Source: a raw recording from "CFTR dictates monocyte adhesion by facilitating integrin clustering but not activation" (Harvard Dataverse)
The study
The authors ask how CFTR, the channel mutated in cystic fibrosis, affects monocyte adhesion and the integrins involved. Flow-chamber recordings were made on three days, with or without the chemokine CCL2 and with 0, 10 or 50 µM CFTR inhibitor.

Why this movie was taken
It is one of many fields recorded to compare monocyte behaviour under flow between these conditions. Here there is 10 µM CFTR inhibitor (compound and timing not recorded) and no CCL2 (inferred from the folder label). The paper describes a chamber coated with P-selectin and ICAM-1. The monocytes' source is not recorded for this assay. Greyscale is transmitted light with DIC-like relief; nothing is labelled, so integrins cannot be seen. Dark bands at top and bottom appear to be the channel walls. Flow runs right to left (inferred). There are 30 raw frames, 0.1 s apart (inferred rate), 0 to 2.9 s, much shorter than most 'Rolling' files (60 s); about 0.97 µm per pixel (inferred). Shear stress and time since flow began are unknown. 'Rolling' names the assay, not each cell's behaviour. The field was not chosen for what it shows.

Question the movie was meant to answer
How do monocytes treated with 10 µM CFTR inhibitor, without CCL2, behave on the coated surface under flow?

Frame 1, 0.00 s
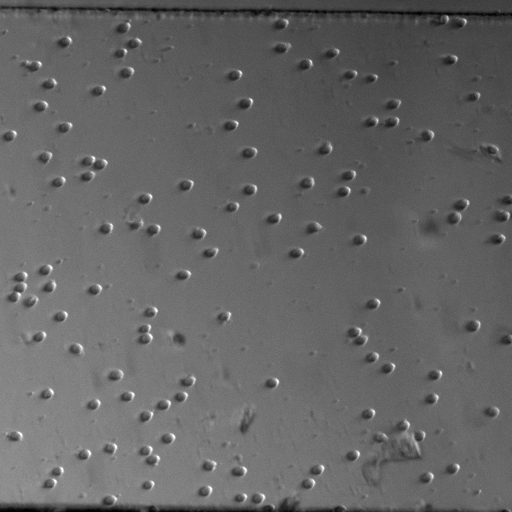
Monocytes are sitting on a coated surface that stands in for inflamed vessel wall. In vessels, PSGL-1 on a monocyte binds P-selectin through bonds that form and break quickly, so the cell is captured from flow and rolls. Integrins such as LFA-1 (αLβ2) and Mac-1 (αMβ2) then bind ICAM-1 and, once activated, hold the cell still. Chemokines such as CCL2 normally trigger much of that activation through a G-protein-coupled receptor. CCL2 is absent here, so selectin tethering plus any basal integrin activity should set the behaviour. CFTR, an anion channel, is exposed to 10 µM inhibitor; the experiment asks whether its activity influences these adhesion steps.

About a hundred monocytes lie in sharp focus in one plane across the channel, so most are probably at or very near the surface. Nearly all are compact and rounded, without the broad, flattened lamella of a spread cell, which suits rolling or recent arrest equally well. Some sit in pairs or short chains, perhaps because attached cells help capture others, though chance could also place them together. A single frame cannot separate rolling from firm adhesion. Displacement along the flow over the next 2.9 s will, and without a matched control here it cannot be attributed to CFTR.

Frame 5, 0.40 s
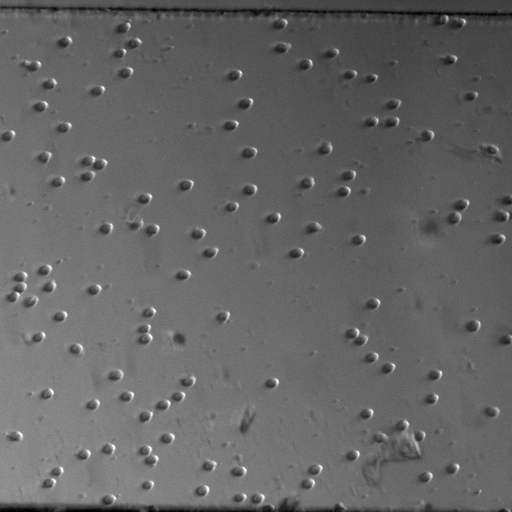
The monocytes now separate into cells that creep downstream and cells that do not move measurably. About 15 advance 1–3 µm in 0.4 s, or roughly 3–7 µm/s, and others creep less, while about half stay within 0.2 µm of their start and surface debris stays put, so this is not stage drift. Cells carried freely, even close to the wall, would normally travel far faster, so the movers are probably rolling: P-selectin–PSGL-1 bonds break at the rear as new ones form at the front. Rotation itself cannot be resolved.

The motionless cells could be held by basally active integrins on ICAM-1, or simply be paused between selectin bond ruptures; 0.4 s is too short to tell. Neighbours can behave independently: one member of a touching pair advances about 2 µm while the other stays, and one cell in a short chain closes on the cell ahead. Grip therefore seems to be set at least partly cell by cell under the same flow.

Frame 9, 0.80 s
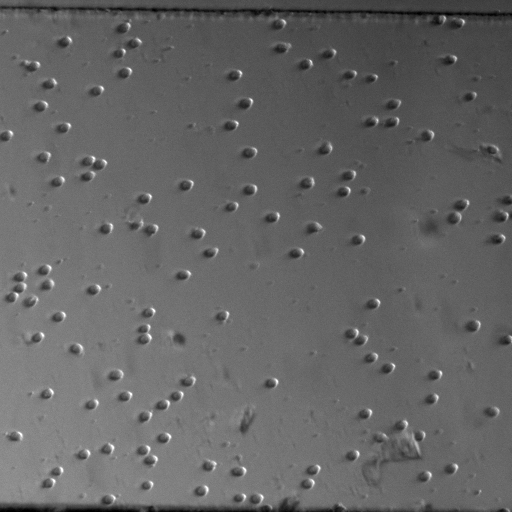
The monocytes now fall into two clear classes: held cells and slow rollers. Just under half have moved no more than about 0.1 µm since the start, while the rest have advanced 0.3–4 µm, with almost nothing between. Among the rollers, speeds are graded: the fastest covers about 3 µm in 0.4 s (roughly 8 µm/s) and many only 0.5–1 µm. Graded rolling fits different numbers of short-lived selectin bonds. The gap suggests that held cells have something more, perhaps many bonds at once or integrin grip on ICAM-1, rather than being the slow end of one continuum.

Near one channel side wall, a roller advances about 2.5 µm while its upstream neighbour creeps 1 µm. Shear is normally lower beside a side wall, so the faster cell probably has weaker or fewer bonds rather than stronger drag.

One cell in the cluster near the downstream end stays motionless until about 0.5 s, then shifts about 2 µm downstream and 2 µm sideways by 0.8 s, as if its bonds are giving way one after another and it pivots on those left. I see no detachment, new capture or spreading.

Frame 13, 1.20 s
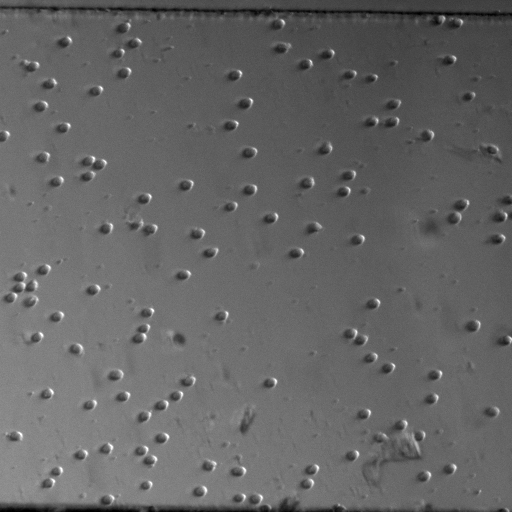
Monocyte adhesion turns out to be jumpy among the mobile cells: a cell can lose its grip and regain it within a fraction of a second. In the downstream cluster, the monocyte that had begun to slip leaps about 15 µm, a little over one cell diameter, mostly between 0.8 and 0.9 s. Faint images at both its old and new positions in a single frame argue against one cell replacing another. It then stops against its downstream neighbour for at least 0.2 s. An average speed of about 150 µm/s or more suggests that its remaining load-bearing bonds failed together. New P-selectin bonds, contact with the neighbour, or both could have caught it. Because this cell was motionless until about 0.5 s, half a second of stillness does not prove firm arrest.

A smaller slip follows in a stacked pair: the cell on one side slides about 4 µm in the last 0.2 s while its partner barely moves. In neutrophils rolling on P-selectin, the breaking of a single membrane tether produces just such a forward microjump (PMC4928115). The held cells stay still, and nearly all the other rollers creep up to about 3 µm.

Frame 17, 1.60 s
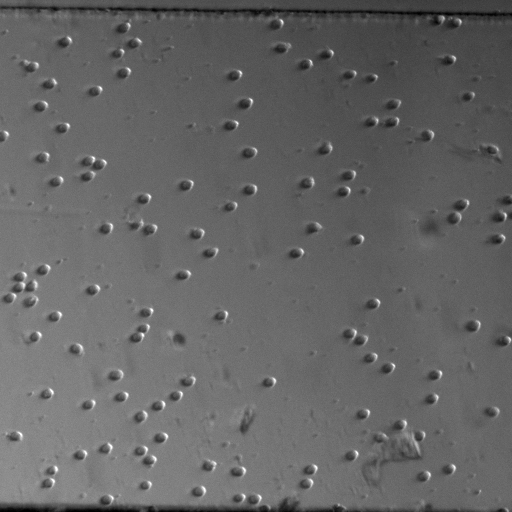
A monocyte now loses its adhesion completely. An isolated, rounded cell near mid-channel has crept about 4 µm since the start and is still attached for most of the 1.3 s frame, already fading with a faint smear ahead of it. It then becomes a long streak that travels downstream and reaches the field edge by 1.6 s. The streak advances about 80–90 µm per 0.1 s, or roughly 0.85 mm/s, about a hundred times the fastest steady rolling seen earlier. This is probably what a monocyte near the wall does without bonds. Its last load-bearing bonds must have failed almost together, and passing close to attached cells did not recapture it.

That speed supports the view that the slow movers are tethered. It also refines my reading of the earlier 15 µm leap: free travel over that distance would take only about 20 ms, so either a brief flight or a slower, partly tethered slip fits.

The held cells remain in place and most rollers creep less than 2 µm. A few slip 3–5 µm, including one member of a touching pair that covers most of its distance within 0.1 s while its partner hardly moves. One loss cannot show that CFTR inhibition weakens adhesion.

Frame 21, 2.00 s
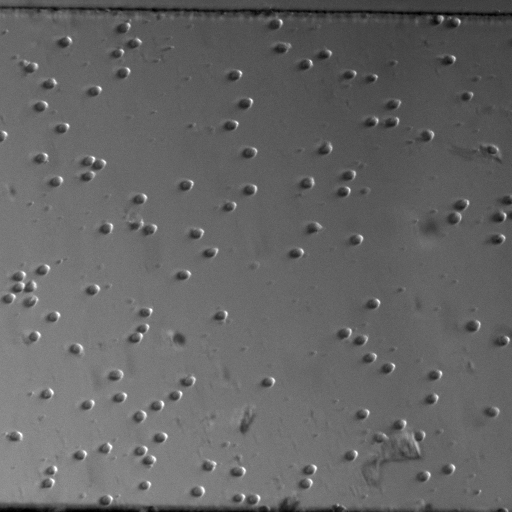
Monocyte adhesion returns to slow, graded bond turnover after the detachment. The freed cell has left the field, and I see no further loss or new capture. Two monocytes advance about 4–5 µm in 0.4 s, or roughly 10–12 µm/s. One separates from a touching upstream neighbour that stays put and moves fastest in the first half of the interval before slowing, as expected if its bonds release and partly re-form. Contact between these two cells was therefore too weak to keep them together. The other, an isolated cell, had hardly moved earlier; it starts after about 1.7 s and proceeds in steps of 1–1.5 µm, so a slow roller can also speed up without a neighbour.

The other rollers shift up to about 2 µm and the held cells do not move. The leaping cell has crept only about 1 µm where it was caught, so that capture site still holds. One motionless monocyte mid-channel tapers to a point on its upstream side; this could be membrane pulled by rear adhesions, though no tether is resolved. The cells remain compact, so integrin-mediated arrest is still not distinguishable from slow selectin bonding.

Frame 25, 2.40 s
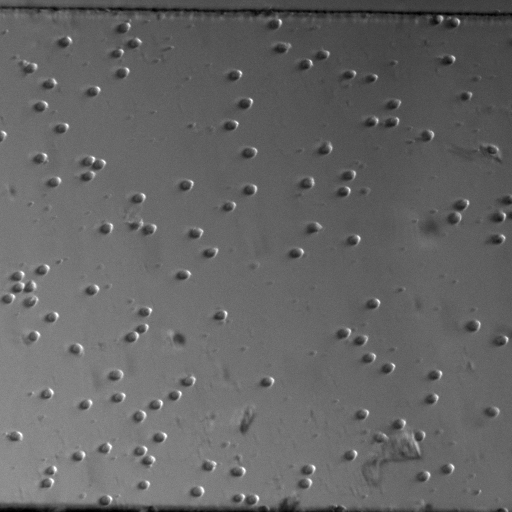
Attached monocytes stay in slow bond turnover while a free cell sweeps past without being caught. From 2.2 s a faint, out-of-focus streak crosses nearly the whole field in the lane near one side wall, moving about 185 µm per 0.1 s, or roughly 1.8 mm/s. That is about twice the speed of the earlier released cell, so this one, probably a monocyte, travels higher above the surface, where receptors on its microvilli are less likely to reach P-selectin.

The largest advance among attached cells is about 4 µm in 0.4 s, or roughly 10 µm/s, by the downstream cell of a touching pair whose partner shifts by less than 1 µm. Most of this comes between 2.1 and 2.3 s and it then nearly stops, as expected if a few P-selectin bonds let go and others take up the load. A few other cells creep 2–3 µm, while the held cells show no displacement.

The mid-channel monocyte with the pointed upstream side neither moves nor rounds up. A lasting taper on a held cell fits a persistent rear attachment, but a fixed cell shape would look the same. I see no detachment, capture or spreading, and whether selectin or integrin holds the motionless cells is unresolved.

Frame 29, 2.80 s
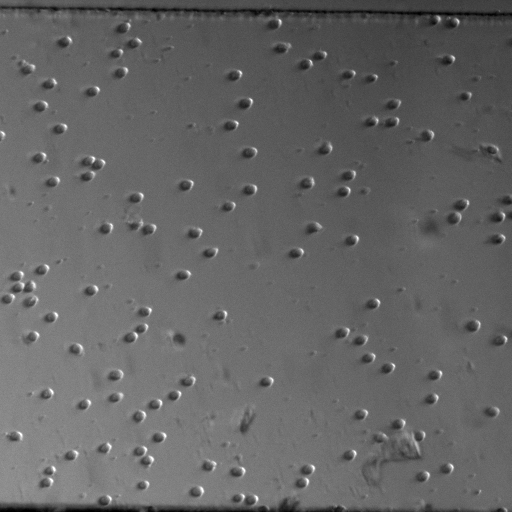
One monocyte slips about half a cell diameter and is held again without a neighbour to stop it. This isolated cell toward the downstream end advances about 7 µm in 0.4 s, with more than half of that in the first 0.1 s, then continues in shrinking steps of about 1.4, 1.0 and 0.8 µm. Surface bonds alone can therefore probably catch a slipping cell. A likely cause is failure of several P-selectin–PSGL-1 bonds together, with surviving or new bonds then taking up the load. The free cell had swept along the same lane just before the slip, so a brief hydrodynamic push or contact may have broken the bonds; one coincidence cannot show this.

In one touching pair, one cell moves about 3 µm while its partner shifts less than 0.5 µm, again showing that grip can differ from cell to cell. The other rollers creep up to 2–3 µm, without clear detachment, new capture or spreading, and the held cells, including the pointed monocyte, keep their place. Under these conditions every attached cell is either strongly slowed or held, but 2.8 s cannot separate integrin arrest from slow selectin bonding, or reveal an effect of CFTR inhibition.

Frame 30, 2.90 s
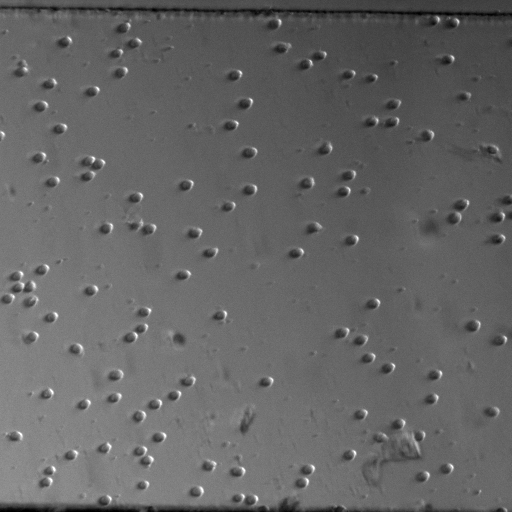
One monocyte slips by about half a cell diameter while nearly all the others hold or creep. This cell, near the downstream end, had been pressed beside a small surface particle, and it had already begun to speed up. In 0.1 s it moves about 7 µm downstream and about 3 µm sideways, ending alongside the particle, which stays put. Several load-bearing P-selectin–PSGL-1 bonds probably failed together. The sideways step suggests that the particle blocked and deflected the cell, so an obstacle as well as bonds may have been holding it. Its average speed, roughly 75 µm/s, is far below that of the earlier detached cell, which fits a partly tethered slip or a very brief release. The movie ends before showing whether it is held again.

One other roller steps about 1.4 µm and the rest move less than 1 µm, with no detachment, capture or spreading. Over 2.9 s, just under half of the cells never moved measurably and the rest crept, with occasional slips and one clear loss, all among the mobile cells. Whether selectin or integrin holds the motionless cells, and whether CFTR inhibition matters, needs longer recordings and matched controls.

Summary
Monocytes resist flow in two ways here: some are held still, others roll slowly. P-selectin–PSGL-1 bonds should permit rolling, while activated integrins on ICAM-1 can arrest cells; neither is visible. Of about 110 cells, 49 move less than 0.5 µm in 2.9 s. The other 63 advance about 2–20 µm (median 6 µm, or 2 µm/s), and no cell falls between 0.5 and 1.5 µm. The gap is already clear by 0.8 s and no cell crosses it afterwards. The rollers advance in uneven steps, as expected if bonds break and re-form.

Grip fails occasionally, and only among the mobile cells. Between 0.8 and 0.9 s, one monocyte in the downstream cluster leaps about 15 µm, then moves less than 2 µm from 1.6 to 2.9 s, so it was held again. By 1.6 s another cell, creeping beforehand, has detached and swept away at roughly 0.85 mm/s. Slips of about 7 µm follow by 2.8 and 2.9 s. Cells stay compact and none visibly spreads.

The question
The movie answers this partly. With 10 µM inhibitor and no CCL2, all but one of the monocytes already on the surface withstand flow for 2.9 s: about 44% do not move and about 56% creep (compare 0.00 with 2.90 s). One clear loss occurs by 1.60 s, and brief slips occur by 1.20, 2.80 and 2.90 s. A free cell crosses from 2.2 s, faster and out of focus, without being caught. I saw no capture from flow; a cell appearing at the upstream edge by 1.60 s could simply have rolled in.

It cannot show whether inhibition strengthens, weakens or leaves adhesion unchanged. Other fields of that day warn against trying: of two more 10 µM fields, one has almost no motionless cells and one has roughly 30% among those that could be followed, while two fields without inhibitor have about 10% or fewer. These were recorded as 'Adherence' fields and may differ in time or position, so fields within one condition differ as much as conditions do. Nor can 2.9 s prove integrin arrest. Single transient tethers of neutrophils on sparse P-selectin with ICAM-1, at low shear, typically last about a second or less (PMC9692129), so a motionless cell probably has many bonds, integrin grip, or both.

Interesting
First, held and rolling cells are regionally grouped. Of 23 cells in the central band away from the downstream end, 19 stay still; of 38 in the downstream half toward one side wall, 29 roll. Neighbours share a state more often than chance predicts. Patchy ligand is possible; lower shear beside the wall alone would not predict this. Confidence is good for the pattern in this field, low for the cause. Label P-selectin and ICAM-1, map flow, and repeat across fields.

Second, touching cells can grip separately. In one stacked pair, one cell advances about 14 µm while its partner moves about 3 µm; in another, one moves 12 µm and its partner not at all. Differing PSGL-1 density, integrin state or local ligand could explain this. I am confident of the motion, not the cause. Image labelled PSGL-1 and activation-sensitive integrin antibodies during flow.

Third, slipping cells can be held again, which may limit loss from the vessel wall. A neighbour may have stopped the leaping cell, but the isolated cell that slipped by 2.8 s slowed with nothing touching it. That slip began just as the free cell passed along its lane, so disturbance by passing cells is worth testing. Use high-speed imaging of sparse cells, with selectin or integrin blockade, to measure slip length and recovery.

